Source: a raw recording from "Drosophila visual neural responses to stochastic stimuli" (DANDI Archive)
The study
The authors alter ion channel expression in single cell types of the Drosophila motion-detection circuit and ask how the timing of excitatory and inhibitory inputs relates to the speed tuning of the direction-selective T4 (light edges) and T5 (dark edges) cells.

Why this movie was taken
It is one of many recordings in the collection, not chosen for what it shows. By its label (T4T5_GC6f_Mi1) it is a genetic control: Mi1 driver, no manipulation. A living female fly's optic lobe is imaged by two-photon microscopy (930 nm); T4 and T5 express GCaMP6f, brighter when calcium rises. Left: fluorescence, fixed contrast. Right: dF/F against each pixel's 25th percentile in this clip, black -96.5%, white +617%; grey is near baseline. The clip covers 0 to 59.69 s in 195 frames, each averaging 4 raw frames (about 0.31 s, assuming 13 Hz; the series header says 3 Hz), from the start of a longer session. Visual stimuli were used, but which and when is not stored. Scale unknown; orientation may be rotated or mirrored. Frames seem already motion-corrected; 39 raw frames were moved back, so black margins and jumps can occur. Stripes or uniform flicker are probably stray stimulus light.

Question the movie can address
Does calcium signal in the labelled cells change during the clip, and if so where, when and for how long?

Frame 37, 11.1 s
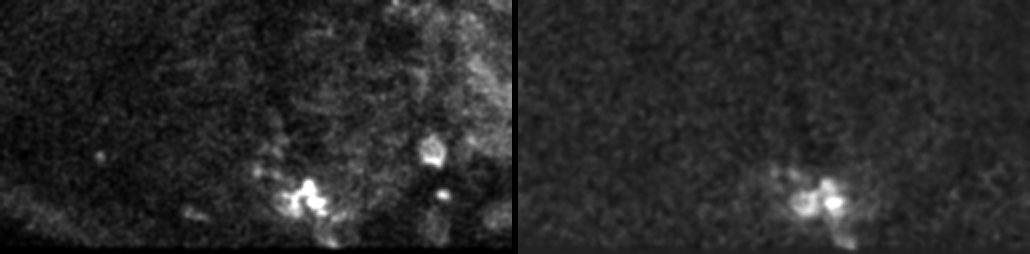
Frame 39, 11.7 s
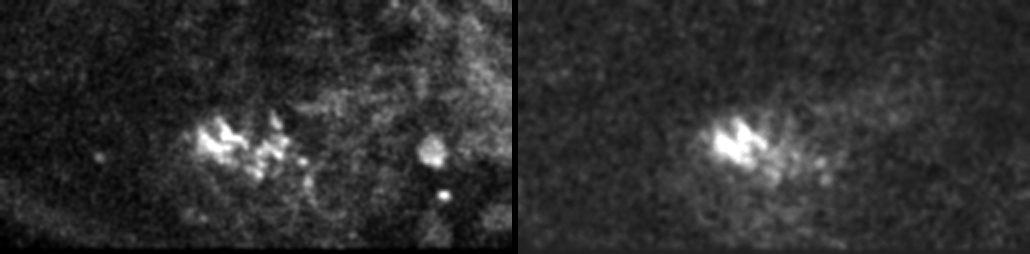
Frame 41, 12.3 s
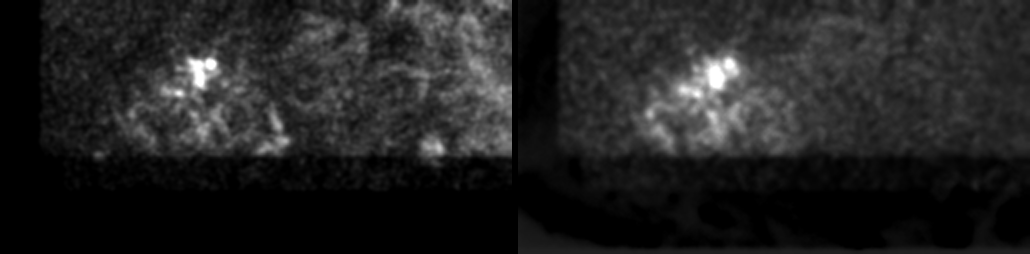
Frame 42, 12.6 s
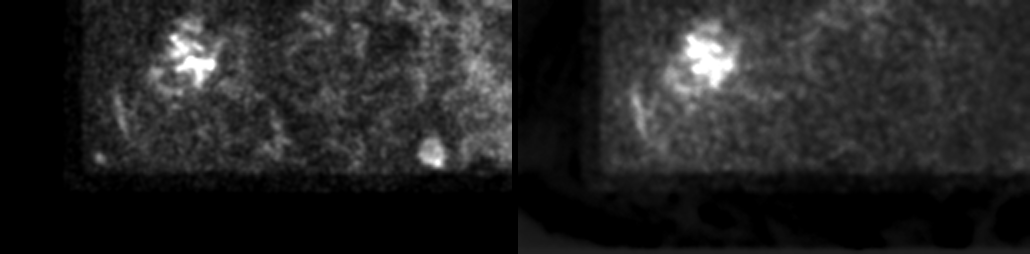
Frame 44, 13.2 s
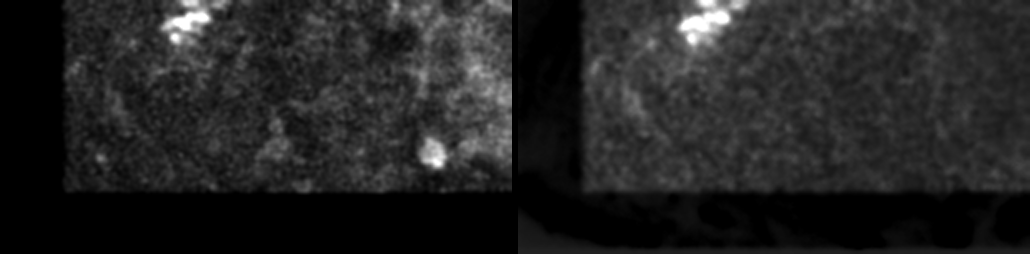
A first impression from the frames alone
Five unevenly spaced onsets fit one strict 12 s clock once direction of travel is included. This revises notes 12 and 18, which doubted a strict rhythm. Onsets in the notes are 10.8, 23.1, 33.2, 45.2 and 58.8 s. Subtracting 0, 12, 24, 36 and 48 s leaves 10.8, 11.1, 9.2, 9.2 and 10.8 s, so the two reversed bouts are early by the same amount and the fifth is exactly in register with the first. The mirror logic also holds at both ends of the path. At the margin, folded times are about 11.1 s (first bout) and 11.5 to 11.7 s (third). At the far edge they are about 13.2 and 9.3 s. The mean of forward and reverse times is about 11.3 s at both sites, and the weak pair (second and fourth bouts) gives about 11.4 to 11.5 s. Inference: edges of equal speed sweep the same visual axis in opposite directions every 12 s, and the site near the margin is crossed close to the midpoint of each sweep. The silence at 55 to 57 s is then simply the wait for the next sweep, not a stimulus these cells ignored. The order (inward strong, inward weak, outward strong, outward weak, then inward strong again) suggests a four-condition cycle or a chance repeat. Absolute seconds depend on the assumed 13 Hz, but equal spacing does not.

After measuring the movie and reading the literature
Fly motion cells follow a 12-second visual stimulus
In this fly and four of five others, waves of calcium crossed the motion-detecting cells about every 12 seconds, twice one way and then twice back, as expected if an edge on the screen was sweeping forth and back.

What is missing first: no stimulus log, no stimulus-free recording and no later part of the session could be examined, so the timing below is seen and its cause is inferred.

T4 and T5 cells report local motion of light and dark edges, and their terminals form a map of visual space. An edge crossing the screen should appear as a calcium front, and an edge going back as its mirror image.

Five of five fronts in this clip fit that. Bouts 1, 2 and 5 run up the field, 3 and 4 run down, and all six gaps are empty. With the lag left free between 4 and 20 s, bout 2 follows bout 1 by 12.1 s and bout 4 follows bout 3 by 12.2 s, well above shuffled pixels. Bout 5 repeats bout 1 at 48.1 s. Forward plus reverse arrival is 46.54 s, sd 0.18, along the path. Reversing bout 3 in time also fits bout 2, and neither contains relocated frames, so relocation did not make the pattern. Averaging four raw frames limits precision to about 0.1-0.3 s. 'Strict' therefore overstates it, and front speeds differ by 27%.

In four of five other flies the bout 3-to-4 lag is 12.1-12.2 s and the mirror holds; the bout 1-to-2 lag is above shuffle in three of five. One recording, rec_15982702, fails. The weak-pair mirror holds well in two of four measurable flies and could not be measured here.

The background supplies a second, less clean clock. It brightens around bouts 1, 3 and 5 and dims around 2 and 4, with a 24-25 s cycle in four of six movies. In the main movie its step does not depend on baseline, as for stray light, but other flies are mixed and its 12 s anti-phase in the main movie is poor. I therefore infer, without proof, light edge, dark edge, light edge back, dark edge back. Strength alone is not a safe label, since light and dark responses are near equal in one clean fly.

The silence is mostly the pause between sweeps, as the reader said. But from about 56 s some other flies already respond, so the last two silent seconds may be an edge elsewhere in the visual field.

The source paper could not be opened. The nearest paper opened, PMC10522332, sorts T4 from T5 by light and dark edges; PMC13211874 starts every T4/T5 recording with such edges. The result is real but ordinary: it recovers the experimenters' schedule. A 0.1-0.3 s dark-edge delay is below one frame and only a lead.

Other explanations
1. Chance fit of irregular bursts (about 0.01). For: 12 s was chosen after seeing the onsets. Against: the free lag search finds 12.1-12.4 s for bouts 3 to 4 in 6 of 6 movies (12.1-12.2 in 5).
2. Intrinsic tissue rhythm (about 0.01). For: no stimulus log. Against: same phase from clip start in main and 4 of 5 other subjects, with direction reversing.
3. Motion, relocation or excerpting artefact (about 0.01). For: 39 raw frames were relocated, affecting bout 1; baseline is a clip percentile; four raw frames are averaged. Against: bout 3 mirrors bout 2 at 58.6 s without relocated frames; the gaps are empty; averaging cannot make a front that moves for 2 s. It does limit timing to about 0.1-0.3 s.
4. Background cycle is partly sustained calcium signal or scattered fluorescence and not screen light (about 0.3). The additivity results are mixed. Would weaken the light/dark reading, not the 12 s result.
5. Strong/weak reflects adaptation or contrast and not light/dark (about 0.12). For: the light/dark ratio varies, near 1 in rec_15982183 (335, 233, 312, 302%) and rec_15982702. Against: strength returns in bouts 3 and 5 of main.

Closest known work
Nearest: PMC10522332 (passages opened): T4/T5 two-photon imaging with screens over 270 degrees, each region assigned to T4 or T5 by response to light v dark edges, following Agrochao 2020 (not opened). That it is the same laboratory is from memory. Same: an edge stimulus that would give these waves. Differs: no sweep timing in the passages read; it says filters kept stimulus light out of the images.
PMC13211874 (passages opened): T4/T5 recordings always started with ON and OFF edges in four directions for region selection, 20 deg/s. Same: edges at session start. Differs: pseudorandom order.
PMC8769539 (passages opened): ON/OFF edges, retinotopic T4/T5, and correction of receptive-field position for response delay. Same principle. Differs: delay from static v moving stimuli.
PMC5047565 (passages opened): topographic T4/T5 maps, gratings. PMC6917495 opened, no match.
Left as new: only the recovered schedule of these archived clips, not a biological finding.

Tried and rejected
Background timing in main: half-crossing intervals 14.7, 7.1 and 15.0 s, contaminated by responses; a quiet-pixel mask also gave no clean 12 s anti-phase. rec_15982702: per-pixel arrival (r 0.25), mirror and free lags fail. Weak-pair mirror 2 v 4: 50 pixels in main, r -0.29 in 15982370, -0.59 in 15982995, -0.98 in 15983302, -0.97 in 15982183: holds well in 2 of 4 measurable flies. Other weak results: 3 v 4 arrival r 0.36 in 15982995; 1 v 3 only 185 pixels, r -0.59 in 15982183; unmirrored r 0.49 v mirrored 0.59 in 15982995. Ordered kymographs are circular for bouts 1-4. Predicted onsets at 71, 81 and 93 s lie outside the clip: untested.

